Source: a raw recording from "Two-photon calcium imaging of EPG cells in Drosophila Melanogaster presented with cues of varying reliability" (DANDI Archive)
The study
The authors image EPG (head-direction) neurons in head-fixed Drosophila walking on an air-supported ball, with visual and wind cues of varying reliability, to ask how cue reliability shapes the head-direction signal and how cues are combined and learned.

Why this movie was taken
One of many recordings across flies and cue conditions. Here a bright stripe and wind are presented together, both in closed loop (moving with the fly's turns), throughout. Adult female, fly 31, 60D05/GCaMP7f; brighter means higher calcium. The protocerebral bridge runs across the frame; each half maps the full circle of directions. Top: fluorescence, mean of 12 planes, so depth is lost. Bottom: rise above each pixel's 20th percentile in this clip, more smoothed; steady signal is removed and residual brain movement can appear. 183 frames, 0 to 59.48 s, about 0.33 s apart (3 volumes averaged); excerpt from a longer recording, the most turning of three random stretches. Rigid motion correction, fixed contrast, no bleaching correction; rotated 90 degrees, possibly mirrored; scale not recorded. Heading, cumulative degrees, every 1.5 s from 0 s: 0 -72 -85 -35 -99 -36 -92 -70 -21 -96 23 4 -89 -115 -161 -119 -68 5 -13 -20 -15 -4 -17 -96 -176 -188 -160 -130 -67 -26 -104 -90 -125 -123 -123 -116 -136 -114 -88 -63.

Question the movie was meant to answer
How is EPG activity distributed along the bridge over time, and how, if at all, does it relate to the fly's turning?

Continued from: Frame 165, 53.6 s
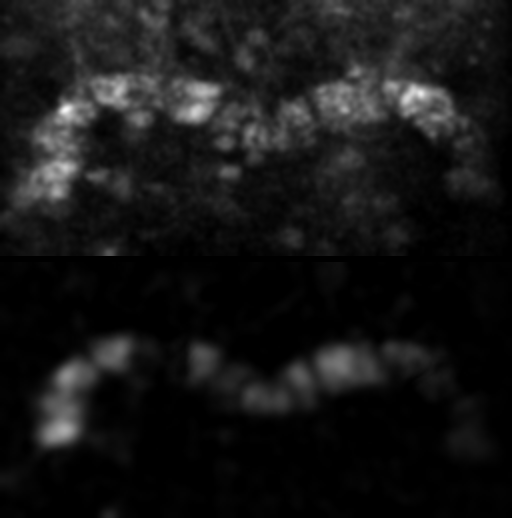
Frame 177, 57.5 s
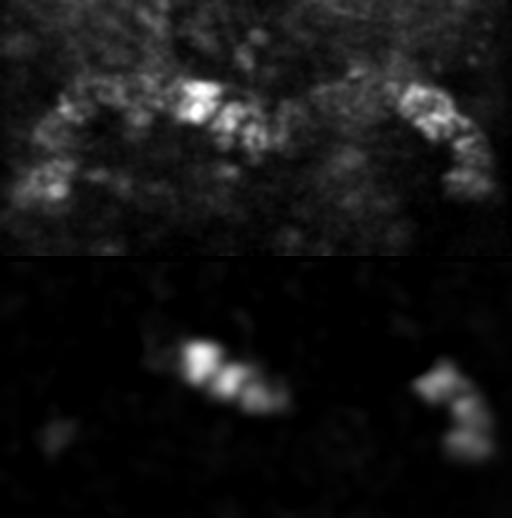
The EPG compass follows the fly back as heading goes from -136 degrees at 54 s to -114 at 55.5 s and -88 at 57 s. The wrapped bump holds until 54.3 s, shedding the residual inner focus, then reverses. By 54.9 s the first half's activity retreats to its far-lateral end while glomeruli around the midline light up. By 55.6 s the first half's inner glomeruli dominate and the other half's lateral ones have joined in, as a rotation back through the bridge's ends should produce.

The bump starts broad, then tightens by 57.5 s as the outer flank and old far-lateral focus fade. Inhibition and calcium decay probably both contribute. The last step moves slightly toward the midline in the first half and laterally in the other, against the sampled turn, perhaps a small unsampled turn or cue correction.

The pattern resembles that at 9.5 s, just after a sample of -92, supporting recovery of the usual offset. The bright far-lateral focus at 54.6 to 54.9 s again shows that position alone does not set dimming.

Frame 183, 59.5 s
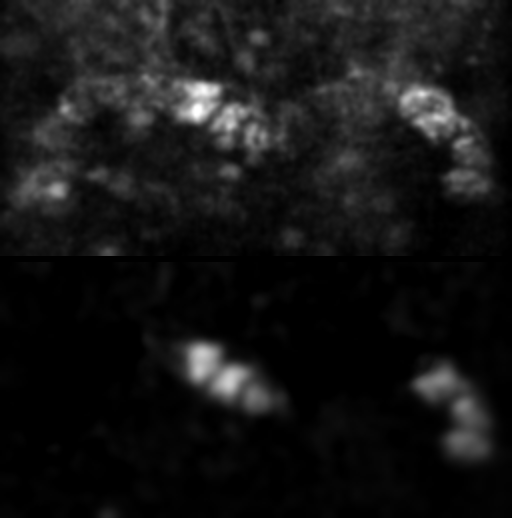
The EPG compass follows one more small turn by shifting the balance of activity across a compact bump. Sampled heading rises from -88 degrees at 57 s to -63 at 58.5 s. Through 58.8 s, the first half's inner glomeruli dim while weak activity appears lateral to its peak. The other half's lateral end fades as its inner flank brightens, the usual direction for this turn. Both shifts then reverse, and by 59.5 s the first half's inner neighbour nearly matches the peak. Heading is not sampled after 58.5 s, so a turn back, cue correction or drift are all possible.

The first half's main peak stays in one glomerulus, supporting coding finer than one glomerulus, probably through graded PEN and cue drive. The first half's far-lateral focus brightens slightly at 57.8 s before fading, so weak drive may have sustained what I had treated partly as decaying calcium.

Overall, the bump usually tracks turning, with occasional brief departures that heading sampled every 1.5 s can neither confirm nor explain away.

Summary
EPG neurons hold one activity bump on the ellipsoid body ring, which their axons display once in each half of the bridge. Recurrent excitation and inhibition are known to sustain it, PEN neurons to rotate it (PMC5440168), and ring neurons to anchor it to cues. Only EPG calcium was imaged here, so the inputs are inferred.

From 0 to 18 s the paired peaks swung back and forth with the fly's turns, toward the midline in one half and laterally in the other when heading fell. From 19 to 25 s a larger turn carried the bump past the bridge's ends and back, showing that the ends join on the ring. From 26 to 32 s it stayed compact and made mostly fine adjustments, with one brief excursion near 28 s. At 33 to 34 s it travelled the opposite way round from the sampled turn, yet arrived where heading predicted, and then followed the fly out to -188 degrees and back. Around 49 to 54 s it left its usual relation to sampled heading before recovering. Tracking resumed afterwards, though the last sampled turn was followed only briefly.

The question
This movie answers partly. The distribution is clear: usually one focus of EPG activity per half, covering a few glomeruli, shifting the same way along the whole bridge and splitting between the ends when it wraps. The halves stay about 21 degrees apart on the ring, close to the 22.5 degrees their wiring predicts (PMC9477501). The relation to turning is strong but inexact. In 21 of 23 sampled steps above 25 degrees the bump moved in the expected direction, the main exception being 33 s, and similar headings often give similar patterns (9.5 and 57.5 s). The match is best with the bump 0.3 to 0.6 s behind heading, a delay that includes calcium kinetics and volume averaging. Stripe, wind and self-motion change together, so this clip cannot separate their influence.

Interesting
1. The bump sometimes dims and spreads before refocusing elsewhere (20.3, 33.7, 53.3 s). This could be competition between a cue-driven focus and the old bump, or blurred fast rotation. Confidence is moderate for the pattern, low for the cause. Faster imaging with synchronized heading, and brief cue jumps with ring neurons silenced, would test it.

2. The bump moves about 1.2 to 1.9 degrees per sampled degree here, leaving out the 33 s reversal. With wind alone, this fly's bump made roughly one turn per turn of heading, so high gain is not a fixed property. Hidden turns, offset drift, true gain changes or uneven spacing of the bridge's direction map could contribute; confidence is low. Full-rate heading, in darkness and with altered closed-loop gain, would test it.

3. Peaks are often weaker when the bump lies near the bridge's ends, though not at 36 or 54.6 s. Uneven GCaMP7f expression, sampling depth or weaker local drive could contribute; confidence is moderate. Normalizing each glomerulus and imaging the ellipsoid body simultaneously would separate these.

